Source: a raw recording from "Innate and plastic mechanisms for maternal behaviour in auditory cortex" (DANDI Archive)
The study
Pups away from the nest emit ultrasonic distress calls, and virgin females can learn to retrieve them while co-housed with a mother and litter. The authors imaged calcium in excitatory or inhibitory neurons of the auditory cortex of female mice during pure tones, recorded pup calls, and calls morphed to be faster or slower. They ask how much cortical sensitivity to calls is innate, and how experience and oxytocin shape it.

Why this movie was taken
It is one of many recordings, made to compare cortical activity across stages of maternal experience. Mouse NV37 (C57BL/6), a pup-naive virgin, is filmed in vivo at baseline, before co-housing; later stages are first retrieval and 24 h afterwards. Two-photon imaging, one grey panel: a calcium indicator (type not recorded) in excitatory neurons, brighter as calcium rises with firing. The session name lists one prototypical call (j8a, with the most common interval between syllables) and two non-prototypical calls (j1a, j3a); sound times are not stored. The clip is an excerpt of 232 frames, 0 to 59.14 s, about 3.9 frames per second, averaged over 3 frames (0.8 s), lightly smoothed, fixed contrast. No motion or bleaching correction; scale not recorded; view may be rotated or mirrored.

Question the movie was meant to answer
Which excitatory neurons, if any, change in brightness while prototypical and non-prototypical calls are played to a naive female, and when?

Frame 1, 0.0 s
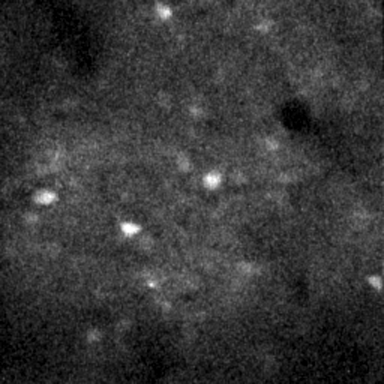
The excitatory neurons of this naive female's auditory cortex sit in a mesh of axons and dendrites, and a few of them hold far more indicator signal than the rest. Such cells receive sound-driven input from the auditory thalamus and from each other, while local inhibitory neurons, unlabelled here, limit how many fire. Spikes open voltage-gated calcium channels, calcium binds the indicator, and the soma brightens quickly, then fades over a second or so as calcium is pumped out.

Five compact somata stand out, a dozen or so others are barely above the neuropil, and that diffuse glow comes from fine processes and out-of-focus cells. The sharp dark oval is probably a blood vessel, which excludes indicator; the broader dark patches may be vessel shadows.

The experiment asks whether these neurons respond to pup calls before maternal experience, and whether the prototypical rhythm is favoured. In other studies, naive auditory cortex responds sparsely to sounds, so a quiet field with few active cells would be expected. One frame cannot separate firing from high resting calcium, strong expression or an unhealthy, indicator-filled cell. The bright somata are therefore only a baseline: a cell that rises and falls is signalling activity, whereas one that stays bright is not evidence of a call response.

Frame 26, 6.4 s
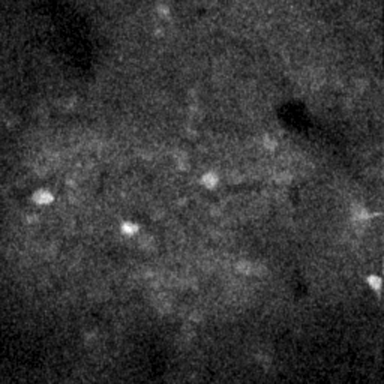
A few excitatory neurons change their signal independently while most of the field stays quiet, which fits sparse firing. The clearest is the soma at the field's edge: it fades until about 3 s, then rises in steps to three times that level by 5.1 s and ends well above its starting level. A stepwise rise is what repeated spikes opening calcium channels would produce. A compact soma near the middle also fades, then gains about two-thirds by 3.6 s before easing, so neither cell is simply filled with static indicator. Another soma near the border of the field, among the brightest at the outset, loses about two-thirds of its signal by 5 s. It had probably fired just before the clip began and is clearing calcium. The bright soma on the side opposite the edge cell stays fairly steady, and I use it as a reference.

Near the edge cell, a diffuse neuron brightens at 6.4 s and shows a thin process, probably a dendrite. It was also briefly brighter around 1 to 2 s, so it may be active repeatedly. The tissue slides sideways by only a small fraction of a soma's width, which cannot produce changes this large in some cells and not others.

Without sound times, these changes could be call responses or spontaneous firing.

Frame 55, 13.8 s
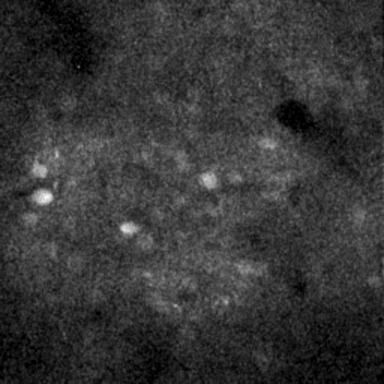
Activity passes from one set of excitatory neurons to another, so the field stays sparse but its active members change. The edge soma declines from its peak until it barely exceeds the neuropil, and the diffuse neuron beside it loses most of its signal by about 9 s, along with its process. The edge cell's low floor argues against a permanently indicator-filled cell. Its decline takes several seconds, longer than the second or so I gave earlier, probably because firing tapered off or a large calcium load cleared slowly. The compact soma near the middle dims by 9 s, rises again by 10.2 s and fades gradually, suggesting repeated bursts.

By 13.8 s a soma next to the steady bright cell lights up within about a second, with specks nearby that may be its dendrites. Its neighbour barely changes, favouring a calcium transient, although new specks elsewhere leave a small focus shift possible. Without sound times, neither this onset nor the repeated bursts can be assigned to a call.

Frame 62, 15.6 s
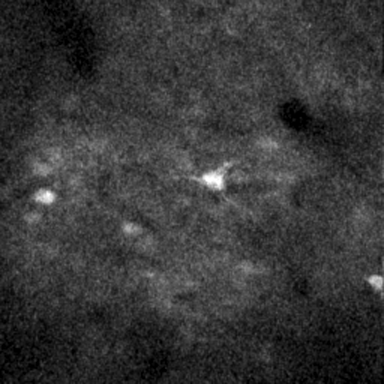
Two separated excitatory neurons, one near the middle and the edge cell that had sunk almost to neuropil level, gain signal nearly together, probably because both fire. The central soma brightens strongly by 14.8 s and fine processes emerge from it, most distinct at 15.1 to 15.4 s, before fading slightly. The added signal fills a three-branched, triangular outline, as expected for a pyramidal neuron whose spikes travel back into its dendrites and open calcium channels there. The edge soma is only beginning to rise at 14.8 s, then is bright by 15.1 s and about five times its earlier level by 15.6 s; the 0.8 s averaging blurs the exact delay between them.

Shared input, perhaps from a sound, could recruit both, but so could chance or arousal.

Other cells lose calcium meanwhile. The soma beside the steady cell peaks at 13.6 s and is almost back to its earlier level by 14.8 s, a brief transient that fits one short burst, and its nearby specks weaken. The compact soma near the middle loses about half its signal by 15.6 s. The tissue slips sideways by about a tenth of a soma's width around 14 s, but the steady cell and the dim somata keep their brightness, so falling calcium explains these losses better than a change of focus.

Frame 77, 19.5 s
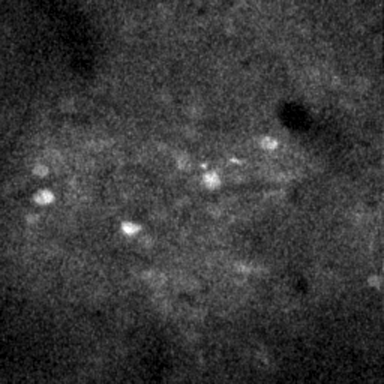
The central excitatory neuron is probably clearing calcium after its burst: its soma fades gradually from 15.6 s, and its branches sink into the neuropil by 18.2 s. The edge soma dims later, mostly between 17.4 and 18.9 s, so the two do not decay together.

A second set then becomes active. The compact soma below the central cell more than doubles its signal between 18.2 and 18.7 s, and the weak soma beside the steady cell doubles over the same half second. Specks that are probably dendrite or axon segments light up beside the central cell from 18.4 s and keep strengthening. The compact soma's dim neighbour and the steady cell do not rise with them, and the tissue slides sideways by less than a tenth of a soma's width, so firing is the best explanation. The near-simultaneous start could reflect shared input or chance.

The soma near the large vessel starts to rise about half a second later and has roughly doubled by 19.5 s, probably as it begins its own burst. None of these onsets can be assigned to a call.

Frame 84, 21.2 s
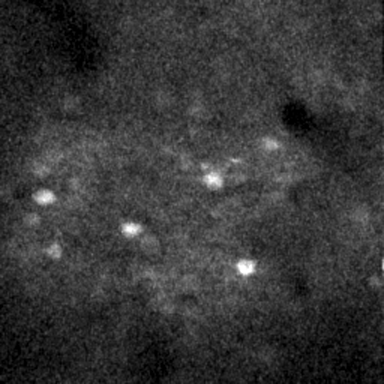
An excitatory neuron below and beyond the central cell, until now a faint patch in the neuropil, probably starts a burst and loads with calcium. Its soma emerges between 20.0 and 20.5 s and keeps brightening to become one of the brightest cells by 21.2 s, about five times its earlier signal. At first it is a ring with a dim centre, as expected for a cytoplasmic indicator kept out of the nucleus, which argues against an unhealthy, indicator-filled cell.

The soma near the large vessel peaks at 20.0 s at nearly three times its resting signal and has lost most of that gain by 21.0 s. A fast rise and a decay of about a second are the signature of a short burst, and the steady cell shows nothing similar. The specks beside the central cell peak with it and then fade, so thin processes probably took part. The compact soma below the central cell shows a thin process, probably a dendrite, at 20.5 to 20.7 s, then dims.

A weak soma below the steady cell begins to rise from 21.0 s. A soma cut by the field's edge also gains signal, but the tissue starts to slide sideways then, which could bring more of that cell into view. Without sound times, none of these onsets can be tied to a call.

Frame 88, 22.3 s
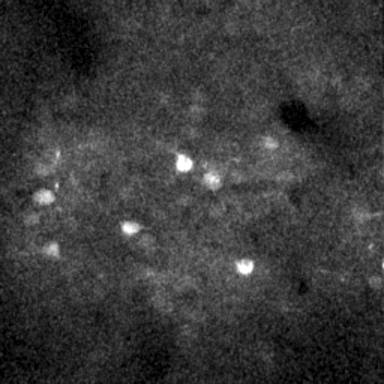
A second strongly active excitatory neuron, immediately beside the central cell, probably fires a burst and loads with calcium. Its soma is barely above the neuropil at 21.2 s, emerges by 21.5 s, shows a slightly dim, probably nuclear, centre by 21.8 s, and is among the brightest by 22.3 s. Averaging smears the onset, so calcium entry may be more abrupt than it looks. A short process, probably a dendrite, becomes visible on the side away from the central cell, which itself dims slightly. Such opposite changes in adjacent cells favour firing over a focus shift.

The weak soma below the steady cell has its own transient: it reaches about six times its resting signal by 21.8 s, shows a process that is probably a dendrite, and is already fading by 22.3 s. The steady cell and dim somata do not follow it, so this too is probably a burst. The specks by the steady cell begin to brighten just after it.

The neuron that loaded around 20–21 s stays bright, so several cells are active within about two seconds. Shared or recurrent input could link them, but so could chance. No call can be assigned.

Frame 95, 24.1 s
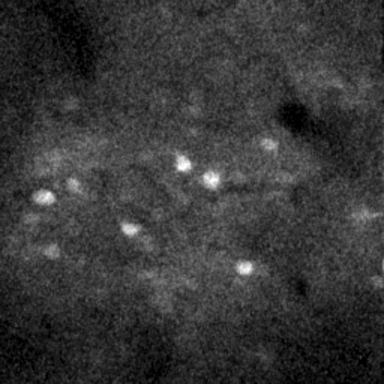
The two adjacent excitatory neurons near the middle exchange roles: the one that loaded around 22 s probably stops bursting and clears calcium, while the central cell fires again. The first stays near its peak until about 23.3 s, then its soma shrinks back in brightness and its short process fades by 24.1 s. The central cell gains about a third by 23.3–23.8 s and then begins to ease. Opposite trends in neighbours again favour separate spiking over tissue movement. The neuron that loaded around 20–21 s also dims, so its burst is probably ending too.

Two other neurons join in. The diffuse neuron near the field's edge more than doubles its signal by 22.8 s and its thin process reappears, its clearest activity since about 6 s. A weaker soma beside the steady cell emerges from the neuropil at 22.5 s and climbs until 23.8 s to almost four times its earlier level, with a faint process that is probably a dendrite, before starting to fall. It keeps rising after the nearby specks have passed their peak, so they are probably not its dendrites. The steady cell and the dim somata show no matching change, so firing explains both rises. No call can be assigned.

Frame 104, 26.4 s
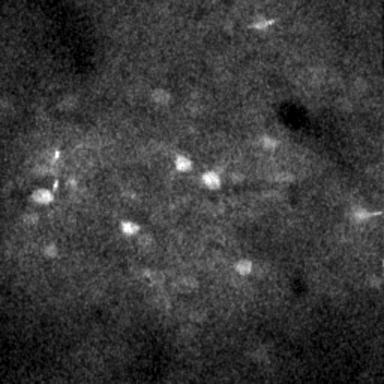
Several excitatory neurons start to load with calcium within about a second, the widest bout of activity so far. From 25.6 to 26.4 s a distant spindle-shaped cell or process appears from almost nothing, the diffuse neuron near the edge doubles its signal and shows its thin process, a faint soma emerges above the central pair, and the central cell regains about a quarter. The dim somata and the vessels keep their appearance, so a change of depth explains this poorly. Shared input, perhaps from a sound or from arousal, is possible, as is chance.

The specks beside the steady cell return by 24.6 s and reach about four times their lowest level by 26.1 s. They look doubled at 24.8 s because the tissue slides sideways during averaging, but that does not explain their gain, so calcium probably enters this process. The weak soma near them fades from 23.8 s as they return, probably clearing calcium after its own brief burst.

The compact soma below the central pair gains about half by 25.1 s and then eases back, which fits another short burst. The neuron that loaded around 20–21 s keeps clearing calcium, its decline slowing after about 25 s. No call can be assigned.

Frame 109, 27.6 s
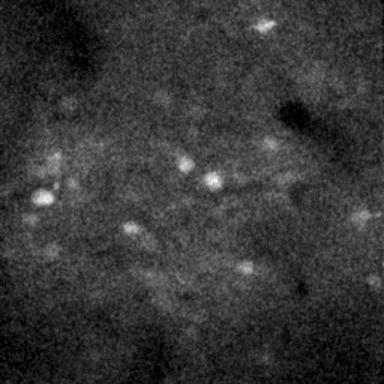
Most of the neurons that were active around 26 s are now clearing calcium, while one is still loading. The distant spindle keeps brightening until about 27.1 s and broadens into a soma with attached processes, so it is probably a neuron still firing. Over the same second the faint soma above the central pair, the diffuse edge neuron with its process, and the specks beside the steady cell all fade. Opposite trends in different cells are hard to explain by one change of depth, and the steady cell and dim somata hold their brightness.

At 27.1 s a faint line joins the specks, so they are probably parts of one thin process. Two tiny specks among the central cells appear and vanish within about a second, which could be brief calcium entry into small processes or their passage through the plane.

The compact soma below the pair loses about 40% of its signal, and the neuron that loaded around 20–21 s dims further, both as expected once firing stops. The central pair remain bright but decline slowly. The tissue slides sideways by about a tenth of a soma's width, too little to matter for somata. No call response can be assigned.

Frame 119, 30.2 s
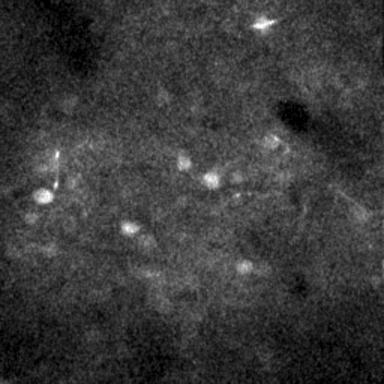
The distant spindle-shaped neuron probably fires a second burst and loads further with calcium. It sags until about 28.4 s, then climbs again to its highest level at 29.7 s, nearly 75% above that dip, with sharp processes on either side of a softer soma. Rebounding before it had cleared suggests a new group of spikes rather than one long decay.

From 29.2 s several thin axons or dendrites become visible elsewhere: a beaded process beyond the central pair, one beside the large vessel, and a long, faint one near the diffuse edge neuron. By 30.2 s the specks beside the steady cell are joined by a continuous line, confirming that they belong to one process. Processes do not grow this fast, so either calcium enters them or they come slightly into focus. The first is plausible because somata and vessels look the same, but several appearing together leaves a small focus change possible for these fine structures.

The compact soma below the pair gains about a third by 29.2 s, probably a modest burst. The neighbour of the central cell brightens slightly near 28.7 s and then keeps fading, while the diffuse edge neuron goes on declining slowly, both probably clearing calcium. No call response can be assigned.

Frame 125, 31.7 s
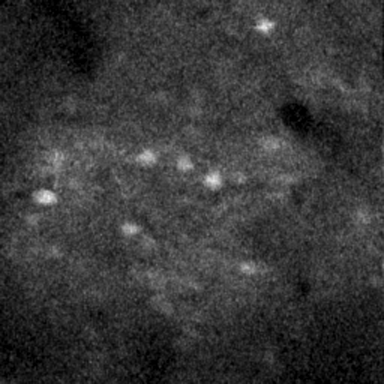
A so far quiet excitatory neuron next to the central pair, on the side toward the steady cell, probably fires a burst and loads with calcium. Its soma is lost in the neuropil until 31.0 s, emerges at 31.2 s, and matches or exceeds its closest central neighbour by 31.7 s. Three-frame averaging would turn an abrupt calcium rise into this short ramp. The central pair, the steady cell and the dim somata change little, all of which favours firing over a soma drifting into the optical section.

Other signals decline as it rises. The process beside the steady cell doubles and fades from 31.2 s; the doubling comes from the tissue sliding sideways during averaging, the fading probably from calcium clearance. The beaded process and the long process near the diffuse edge neuron are lost, and a different thin process appears beyond the large vessel. The distant spindle is past its peak and dims steadily. The compact soma below the pair loses about a third of its signal between 30.7 and 31.7 s while its dim neighbour stays visible, which fits calcium clearance after its small burst. No call can be assigned.

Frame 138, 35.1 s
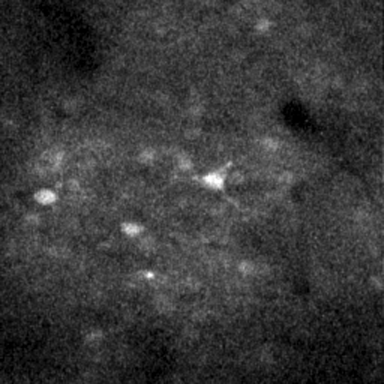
The brighter of the central pair, the one farther from the steady cell, probably fires a strong burst at the end of this interval. Its soma changes little until 34.6 s, then by 35.1 s becomes one of the brightest cells, triangular with three branches, probably dendrites, as a pyramidal neuron would be. The added signal has the same three-branched outline as at 15 s, so probably the same neuron fires again and back-propagating spikes load its branches. The compact soma below starts to recover at 34.6 s and has doubled by 35.1 s, after dimming until 34.3 s. The rest of the central group does not rise with them, which favours firing.

The neuron that emerged around 31 s loses half its signal in about three seconds, consistent with calcium clearance. The edge soma has a small, brief rise near 33.3 s and then dims.

From 33.5 s a compact bright spot with a faint companion lights up below these cells, reaching more than four times its earlier level by 34.1 s before fading. It is probably a process cut in cross-section, and its sharp rise and decay suggest calcium entry rather than movement, since its surroundings hold still. A weak soma far below the compact cell also brightens from 33.5 s. No call can be assigned.

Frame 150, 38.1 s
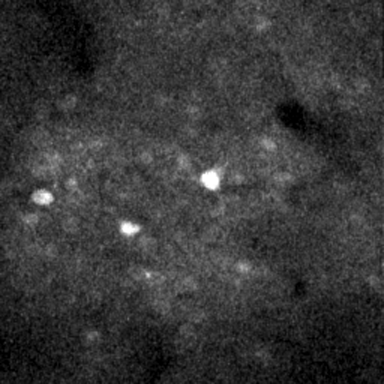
The compact soma below the central group probably fires a strong burst and loads with calcium. It brightens sharply between 35.1 and 35.6 s, peaks near 36.1 s with a thin dendrite-like process reaching toward the steady cell, dips by 37.1 s and is back near its peak by 38.1 s. Its dim neighbour and the steady cell show no matching rise, so movement cannot explain this. The dip and recovery suggest two groups of spikes rather than one slow decay.

The pyramidal-like neuron stays bright, but its branches fade after about 36.1 s. By 38.1 s the bright shape in its place is rounder and slightly displaced, filling the side where the triangular soma had been weaker while the flank carrying the upper branch dims. This is probably a second neuron overlapping the first in depth and starting to fire. A change of focus within one cell is the alternative, but the vessels and dim somata look unchanged.

The process beside the steady cell brightens at 35.6–36.6 s and then fades, probably as calcium enters and clears. The weak soma far below the compact cell peaks near 37 s.

This overlapping activity could reflect shared input or chance; no call can be assigned.

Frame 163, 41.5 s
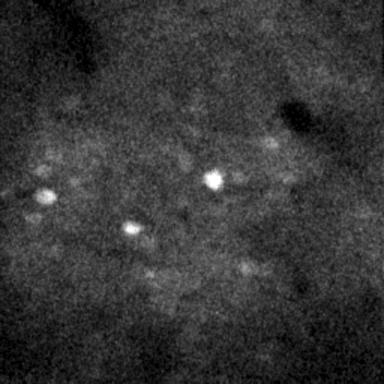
The round soma at the centre probably continues a strong burst and then begins to clear calcium. It is already very bright at 38.1 s and swells by 38.7 s, as a short branch and a long, curved process opposite it, a dendrite or possibly the axon, stand out until 39.2 s. Spikes invading these processes would load them. The curved process leaves the soma on a different course from the three branches seen at 15 and 35 s, and the flank of the triangular cell dims as it appears. The simplest reading is that a second neuron, overlapping the pyramidal-like one, is now the active cell, although a slight change of focus within one neuron cannot be ruled out. The long process is lost by 39.9 s, while the soma stays at the display limit until about 41.5 s. Thin branches can clear calcium faster than a soma because of their larger surface for their volume.

The compact soma below loses nearly half its signal by 40.2 s and then regains most of it by 41.2 s. The steady cell is near its brightest while the compact one falls, so movement does not explain the dip; clearance followed by another burst does. A weak soma above the steady cell gains slightly by 41.0–41.5 s, perhaps through minor firing. No call can be assigned.

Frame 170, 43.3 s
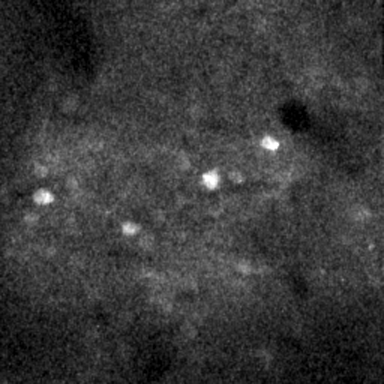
The excitatory neuron beside the large vessel probably fires a burst and loads with calcium. Its soma is a weak glow until about 42.5 s, rises clearly by 42.8 s and is among the brightest cells by 43.3 s, more than three times its resting signal and still climbing. The steady cell and the faint soma beyond the central neuron show no comparable gain, and the tissue shifts only slightly sideways, so movement cannot explain so large a rise. The cell had a briefer, weaker burst at 20 s, so it is capable of repeated activity.

The diffuse neuron near the field's edge also regains signal between 41.5 and 42.8 s, modestly and without its process, perhaps from a few spikes. The compact soma below the central neuron fades gradually, as expected if it is clearing calcium from its latest burst. The round central soma leaves the display limit and declines slowly, from slow clearance or residual firing. Its dim ring-like neighbour and a distant speck stand out by 43.0 s, too weakly to separate firing from a small focus change. The active set has changed again, but no call can be assigned.

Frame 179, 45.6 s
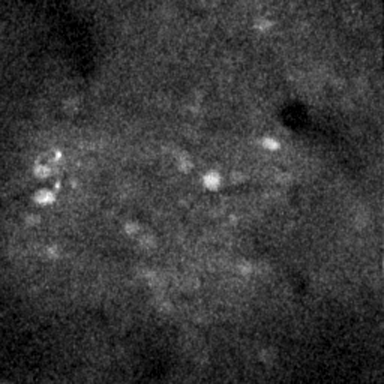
The neurons that burst earlier are probably clearing calcium while another group starts to load. The compact soma below the central neuron falls to a weak glow by about 44.5 s and then levels off, while its dim neighbour holds, so fading firing explains this better than defocus. The vessel-side neuron stops climbing after 43.5 s and declines modestly, as does the central soma, suggesting that both have passed their peaks.

The distant spindle and a weak soma below the steady cell rise together at 44.0–44.5 s to two or three times their earlier signal. The specks beside the steady cell climb from 44.0 s and become very bright by 45.6 s. The weak soma above the steady cell stays dim until 45.1 s, then nearly triples by 45.6 s. Because these onsets are staggered and the vessels and dim somata keep their appearance, firing is a better explanation than a shift in depth. Shared input or chance could group them.

A faint arc seems to link the soma above the steady cell to the upper speck. However, the specks were bright near 26, 30 and 36 s without that soma, so they probably belong to a process of another neuron passing by. No call can be assigned.

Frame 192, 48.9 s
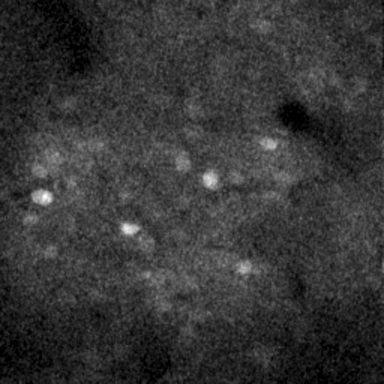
The compact soma below the central neuron probably fires another strong burst, having largely cleared calcium from its earlier ones. It stays weak until 46.6 s, begins to rise by 47.1 s, reaches about three times its floor by 47.6–47.9 s, and eases by 48.9 s. Its dim neighbour barely changes, so focus cannot explain the rise. Near-complete recovery before reloading shows that this cell's earlier brightness was not a static, indicator-filled state.

The soma above the steady cell peaks at 45.8 s and has lost about half of its gain by 46.6 s, settling by 48.6 s at a slightly raised level. Such a brief transient fits a short burst followed by clearance. The paired specks fade more slowly and are nearly gone by 48.9 s. Their different time courses, with the steady cell unchanged beside them, argue against a joint loss of focus. The weak soma below the steady cell and the distant spindle also decline, as expected after their 44 s rise.

The vessel-side and central neurons keep dimming, consistent with calcium clearance after their bursts. The neuron that loaded around 20–21 s gains modestly by 48.4–48.9 s, possibly a smaller burst. The recurrent burst cannot be assigned to a call.

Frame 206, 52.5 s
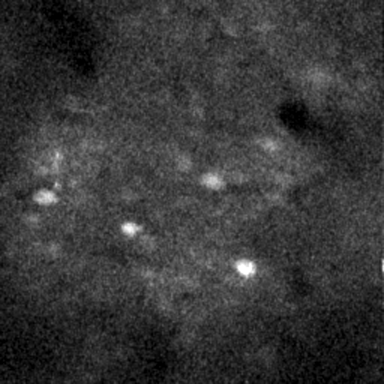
Two excitatory neurons probably fire bursts in sequence. The compact soma below the central neuron first clears much of its calcium, fading until 50.2–50.7 s while its dim neighbour holds. It then reloads by 51.2 s and peaks near 51.7–52.0 s with a short process, probably a dendrite. This drop and rebound, about four seconds after its previous rise, point to separate bursts rather than one long calcium plateau. A small, faint soma or process far above the central cell lights up shortly before, between 49.9 and 50.7 s.

The neuron that loaded around 20–21 s is still weak at 51.2 s, but brightens abruptly by 52.0 s, again with a dimmer, probably nuclear, centre, and is the brightest cell by 52.5 s. Its small gain at 48.4–48.9 s did not last. A soma cut by the field's edge lights up at about the same time, so shared input is possible, as is chance.

The process beside the steady cell reappears from 51.2 s. By 52.5 s the steady and central somata are smeared because the tissue is sliding sideways. That motion could bring more of the edge-cut cell into view, but a similar slide near 50.5 s left that cell dark, so part of its gain is probably calcium. No call can be assigned.

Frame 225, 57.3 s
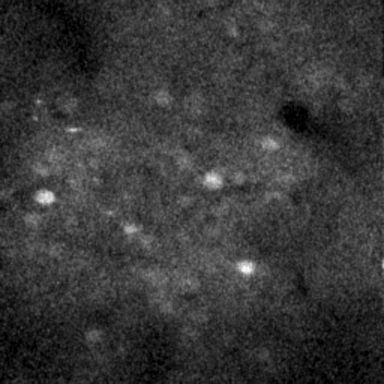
Two neurons fire again briefly before the active group begins to clear calcium. The compact soma below the central neuron dips until 53.0 s, regains about a third by 53.8 s, then falls to a weak glow by 57 s while its dim neighbour and the steady cell hold. The central soma gains about 40% by 53.3 s and shows fine branches at 53.3–54.0 s. The added signal has the same triangular outline as at 15 and 35 s, so the pyramidal-like neuron is probably active again, less strongly.

The neuron that loaded around 20–21 s climbs to the display limit by 53.3 s and holds until about 54.5 s. It then declines over the next three seconds, though it remains one of the brightest cells. It falls later and proportionally less than the compact soma, so each cell probably clears its own load after its own last spikes. The edge-cut soma flashes at 53.0 s, when the tissue has slid furthest, and again more weakly near 56 s, so movement contributes to it.

A weak soma far below the compact cell loads from 53.3 to 54.0 s and stays raised. The process beside the steady cell fades by 54.8 s, and a different bright streak appears by 55.3–55.8 s in a place that had been dark throughout, probably calcium entering another process. A faint soma above the central group starts to rise at 57.1–57.3 s. No call can be assigned.

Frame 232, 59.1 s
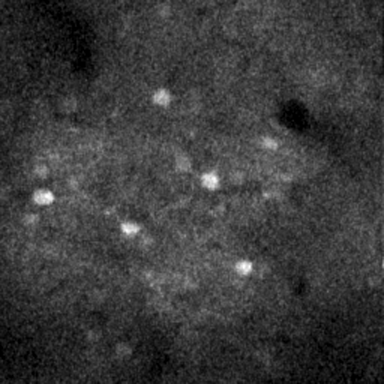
A little-active excitatory neuron above the central group probably fires and loads with calcium. Its faint soma strengthens by 57.9 s, is clearly brighter by 58.4 s, and peaks near 58.9 s at almost three times its 57.3 s level. Its steady climb over nearly two seconds suggests a train of spikes rather than a single one. The steady cell and dim somata do not brighten with it, and the bright streak and specks near the steady cell fade meanwhile, so calcium entry explains the rise better than a change of depth.

The compact soma below the central neuron then reloads, probably with a new burst. It is weak until 58.6 s and has about doubled by 59.1 s, while its dim neighbour does not rise. A soft soma beside the central neuron emerges and the central soma gains about a fifth in the same half second. The neuropil brightens slightly too, so these smaller gains may partly reflect a diffuse change.

Over this minute, a few neurons burst at different times, the compact soma repeatedly, fitting sparse activity in a naive cortex. Without sound times, the clip cannot show whether either call type drove any of it.

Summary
Excitatory neurons of auditory cortex integrate input from the thalamus and from each other. Their spikes admit calcium, which brightens the indicator until the calcium is cleared. Local inhibition, unlabelled here, helps keep such firing sparse; in awake rat auditory cortex, sounds drive fewer than 5% of neurons strongly at any instant (PMC2214813).

Over this minute, most cells stayed near neuropil level while the active set kept changing. The edge soma loaded at 3–5 s and again at 15 s, when the branched, pyramidal-like central neuron also fired. The vessel-side cell had a brief transient at 20 s. The 20–21 s cell followed, then a soma below the steady cell (21–22 s), the central cell's neighbour (21.5–22.3 s), the distant spindle (26–27 and 29–30 s) and another central cell (31.2–31.7 s). The pyramidal-like neuron reloaded at 35 s, and a round soma overlapping it stayed bright from 38 s. The vessel-side cell fired strongly at 43 s, the soma above the steady cell at 45–46 s, the 20–21 s cell again at 52 s, and a cell above the central group last, from 57 s. The compact soma reloaded repeatedly.

The tissue slid sideways by at most about a tenth of a soma's width. Vessels, the steady cell and dim somata kept their appearance, so most changes are probably calcium rather than depth shifts. Thin processes and the edge-cut cell are less certain.

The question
The movie answers this partly. It identifies neurons that change brightness and when, but not whether calls caused the changes. The best candidates are the compact soma (3.6, 10, 18.4, 35, 41, 47, 51 and 59 s, with smaller rises between), the 20–21 s cell (20.2–21.2 and 52 s), the central cell's neighbour (22 s), the vessel-side cell (19.5 and 43 s), the pyramidal-like central neuron (14.6 and 35 s), the edge soma (3.6–5 and 15 s), the spindle (26 and 29 s), the soma above the steady cell (13.1 and 45 s), the soma below it (21 s), the 31 s cell and the late cell (57–59 s). Onsets bunch loosely, near 21–23, 26, 34–35 and 51–53 s, but not clearly more than independent cells could by chance.

Without sound times, prototypical and non-prototypical calls cannot be compared, and spontaneous firing remains possible. One excerpt from one naive female cannot show innate tuning or an effect of experience.

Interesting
1. The compact soma bursts repeatedly at uneven intervals while its dim neighbour barely changes. This could mean selective sound drive or intrinsic excitability. I am confident of the bursts, but not of their cause. Aligning the full recording to sound onsets, with silent trials as controls, would test this.

2. The central "cell" is probably two overlapping neurons. At 15, 35 and 53 s the added signal is triangular with three branches; from 38 s it is a round, slightly displaced soma with a different, curved process, while the triangular flank dims. I am fairly confident, but a small focus change within one neuron is the alternative. An image stack through depth would settle it. It matters because pooling them would give one false response profile.

3. Calcium signals last very differently: half-decay is about half a second in the soma above the steady cell at 13.6 s, but two to three seconds in the 20–21 s cell's first burst, the 31 s cell and the spindle. Continued firing or slow clearance of a large, indicator-buffered load could explain this, and cells at the display limit hide their true peaks. The difference is clear; the mechanism is a guess. Simultaneous cell-attached recording would separate the two. Since sounds can also evoke small body movements in mice (PMC9905016), filming the animal would show whether arousal or movement accompanies these bursts.

